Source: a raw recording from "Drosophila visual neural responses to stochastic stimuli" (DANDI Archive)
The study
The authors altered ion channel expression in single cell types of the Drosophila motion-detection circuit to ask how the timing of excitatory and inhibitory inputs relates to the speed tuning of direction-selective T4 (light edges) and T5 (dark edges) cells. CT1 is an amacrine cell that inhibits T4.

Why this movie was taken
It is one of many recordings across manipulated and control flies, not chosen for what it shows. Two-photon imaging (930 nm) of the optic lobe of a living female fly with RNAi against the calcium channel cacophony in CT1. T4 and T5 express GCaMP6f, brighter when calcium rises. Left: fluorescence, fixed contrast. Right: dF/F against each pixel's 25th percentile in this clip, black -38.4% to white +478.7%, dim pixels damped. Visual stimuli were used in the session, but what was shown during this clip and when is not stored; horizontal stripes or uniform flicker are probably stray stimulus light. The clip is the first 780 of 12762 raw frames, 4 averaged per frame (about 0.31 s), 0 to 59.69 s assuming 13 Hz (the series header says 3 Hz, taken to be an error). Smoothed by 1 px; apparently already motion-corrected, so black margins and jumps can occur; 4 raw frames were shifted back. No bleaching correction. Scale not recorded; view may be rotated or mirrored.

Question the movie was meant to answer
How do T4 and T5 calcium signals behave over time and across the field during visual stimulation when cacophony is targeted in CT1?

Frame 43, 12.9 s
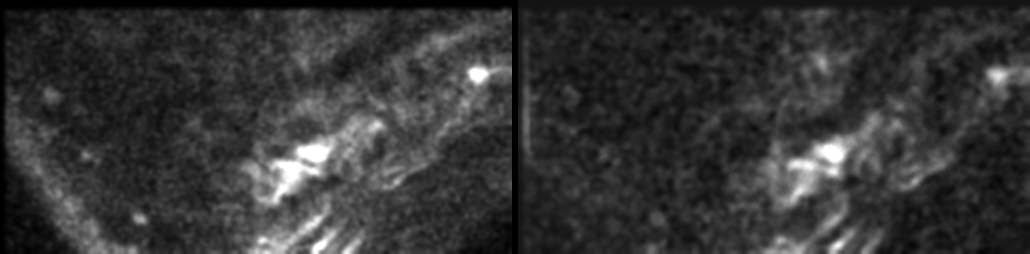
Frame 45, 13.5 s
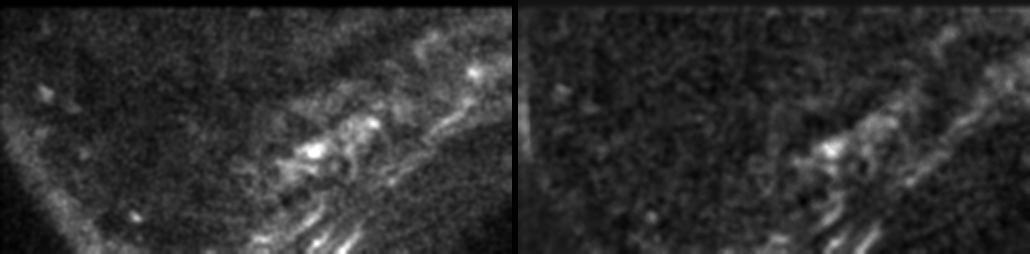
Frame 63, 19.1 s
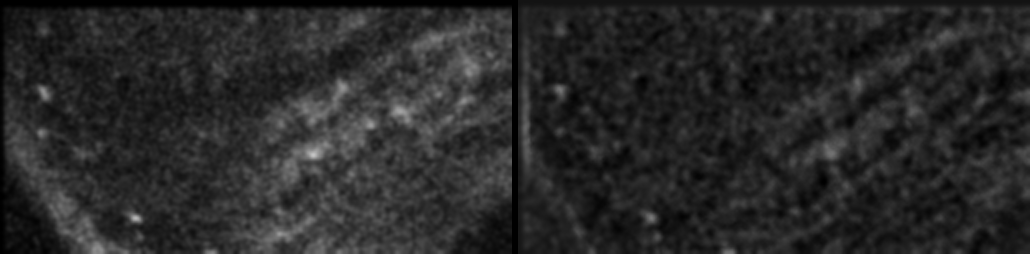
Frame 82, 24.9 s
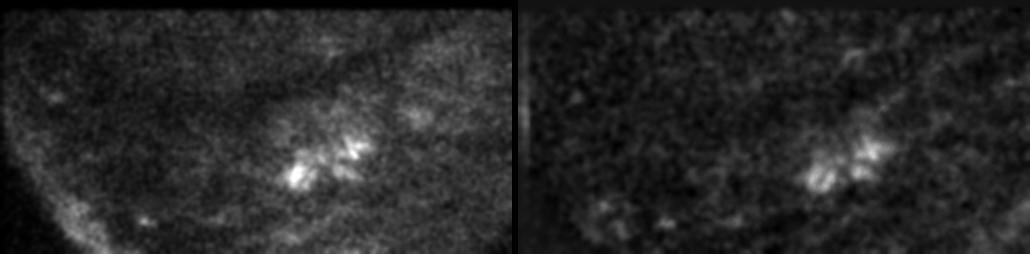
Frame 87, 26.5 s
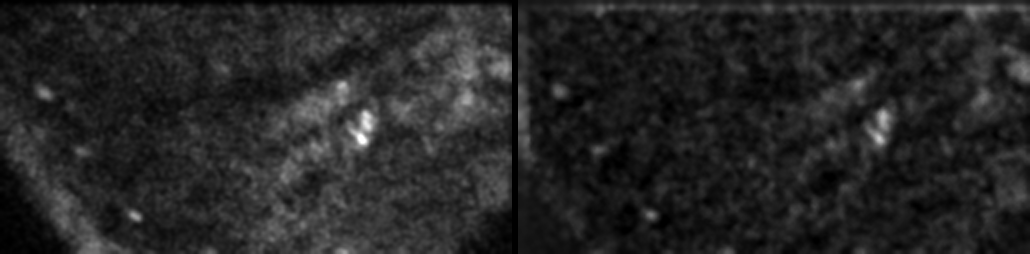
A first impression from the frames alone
The late, lingering activity changes band when the sweep direction changes. After the two inward sweeps, from the outer band toward the central band, the lingering activity sits in the central band (about 13 to 17 s; pair of strands at 26.5 to 27.1 s). After the outward sweep it flickers in the central band, then settles across the dark gap in the upper band (37.2 to 41.5 s). After the fourth bout, which also moves away from the central band, a spot brightens at nearly the same upper-band place (49.2 s). T4/T5 terminals are known to sort by preferred direction into lobula plate layers, so this may show direction selectivity surviving CT1 cacophony knockdown. The notes treat these late sites separately and do not link band to direction. Main weaknesses: a compact spot persists at the upper-band site, so the 49.2 s event may be refocusing, and there are only four bouts.

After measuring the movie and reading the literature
Late activity sits in different rows between sweeps
In one fly with a calcium channel targeted in one inhibitory neuron, activity after two moving edges sat mostly in one row of motion-cell tissue, and after a later edge going the opposite way it moved, after a delay, to the neighbouring row; with one firm case for the opposite direction, this cannot show that the row depends on direction.

T4 and T5 terminals are sorted by preferred direction into lobula plate layers (established; PMC8769539; PMC5047565). The first reader saw late activity in different bands after opposite sweeps and suggested direction selectivity surviving cacophony knockdown in CT1.

The tests that matter most came out against that link. The lower row answers both light-edge directions equally (index -0.01). Neither upper-row late site clearly prefers the second direction (-0.07, +0.20). The full rule appears in 0 of 5 other movies. The fourth window depends on the baseline, with the upper row ahead in 6/6, 4/6 or 1/6 frames. Alignment to stimulus records cannot be done here.

What is seen is narrower. In this clip the late signal lies mostly in the lower row after the first two sweeps (upper ahead in 0/23 and 0/7 frames). In the third cycle it begins in the lower row (0/4) and then lies mostly in the upper row (15/15). These counts survive every registration, baseline and row-length choice tried, and hold in odd and even frames. The two row positions are about 20 half-resolution pixels apart. So three of four windows are firm, and only one of them belongs to the second direction. Two random rows would fit one of the two mappings a quarter of the time.

The sweeps do reverse. Two run one way and two the other here; the same order is tracked for all four sweeps in two controls and for the light sweeps in a second CT1-RNAi fly. Signal in the darkest pixels steps up and down twice in 5 of 6 movies. I infer stray light from a light then a dark edge in each direction, so polarity and direction are separable in principle.

The activity is not simple lingering. In cycle 3 the lower row goes nearly quiet, fires again at 36.6 s, and the upper row then peaks at 38.2 s. The second CT1-RNAi fly has a similar upper-band event at 38.2 s after the third sweep only, yet its lower band re-fires after both directions, the kind of pattern the reader said would refute the link. A control also has late activity.

Some direction bias during the sweeps is visible: the upper row leans to the second direction (-0.46, -0.21), and the lower row's dark-edge response to the first (+0.93). My best account is ordinary edge responses with partial bias, then re-activation of a few terminals. Cause, layer identity and any role of CT1 are untested. The source paper could not be opened.

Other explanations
1. Direction-sorted persistence in opponent layers: about 12%. For: 3 of 3 firm windows agree; other2 upper site means 52 after light edge B and 6 after A (site picked after viewing). Against: the five points above, and other2 lower band 54 after A and 44 after B.
2. Chance placement with no contribution from bias: about 15%. For: with two rows at random, the three firm windows fit one of the two mappings with probability 1/4 (arithmetic); other flies follow no common rule. Against: the upper event in main and other2 reaches half-maximum at frames 122 and 123. Lower-row late traces of the two flies are not aligned (lag-0 r 0.06 and -0.06), nor upper in late 1 (-0.21), so shared timing is not established.
3. An unlogged stimulus event at about 36.6-38.2 s, compatible with any of these: cannot be excluded. Events fall at 36.6/36.9 s and 38.2 s in main/other2, and at 36.6 s in control other5. No clear stray-light step then.
4. Registration, averaging, excerpt or focus: under 3% for the cycle 3 row change (same in unregistered frames and in odd and even frames); substantial for cycle 4, which is baseline-dependent. Averaging 4 raw frames cannot move a signal between rows, but may hide the order of events within 0.31 s. The excerpt (780 of 12762 frames) is the main limit: it leaves one cycle per condition.

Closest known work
Nearest: PMC8769539 (opened, passages read): GCaMP6f in T4/T5 terminals of the lobula plate, light and dark edges in eight directions, tuning by layer A-D. Same: indicator, compartment, edges. Differs: no CT1 manipulation; no post-sweep row change in the passages read.
PMC5047565 (opened, passages read): the cardinal directions activate specific sublayers. Differs: gratings, GCaMP5, responses during motion.
PMC8371135 (opened, passages read): CT1, Tm2 and Tm9 carry ON information to T5; no late row-specific activity in the passages read.
PMC5582866 (abstract only): all four T4 and T5 subtypes are directionally tuned.
Left as new: only that late re-activation changes row within one cycle in this fly, not shown to be direction-dependent.

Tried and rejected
Robustness to registration, baseline, row length and odd/even frames: cycles 1-3 pass, cycle 4 fails under other baselines. Refocusing as sole cause: not supported by static spots or sharpness. Grouping of whole maps by direction, against the claim: main late r12=0.63 and r34=0.50 but r24=0.47; main sweeps r13=0.61 above r12=0.45, and r34=0.07; other2 late r12=0.14, r34=0.07, r13=0.40; other5 late r12=-0.04, r13=0.66; other6 late r12=-0.12, r13=0.66. Late-site indices: no common rule. Time-locking between flies: upper site r=0.94 in cycle 3, other comparisons fail. Searches for persistent T4/T5 activity after motion found no match.

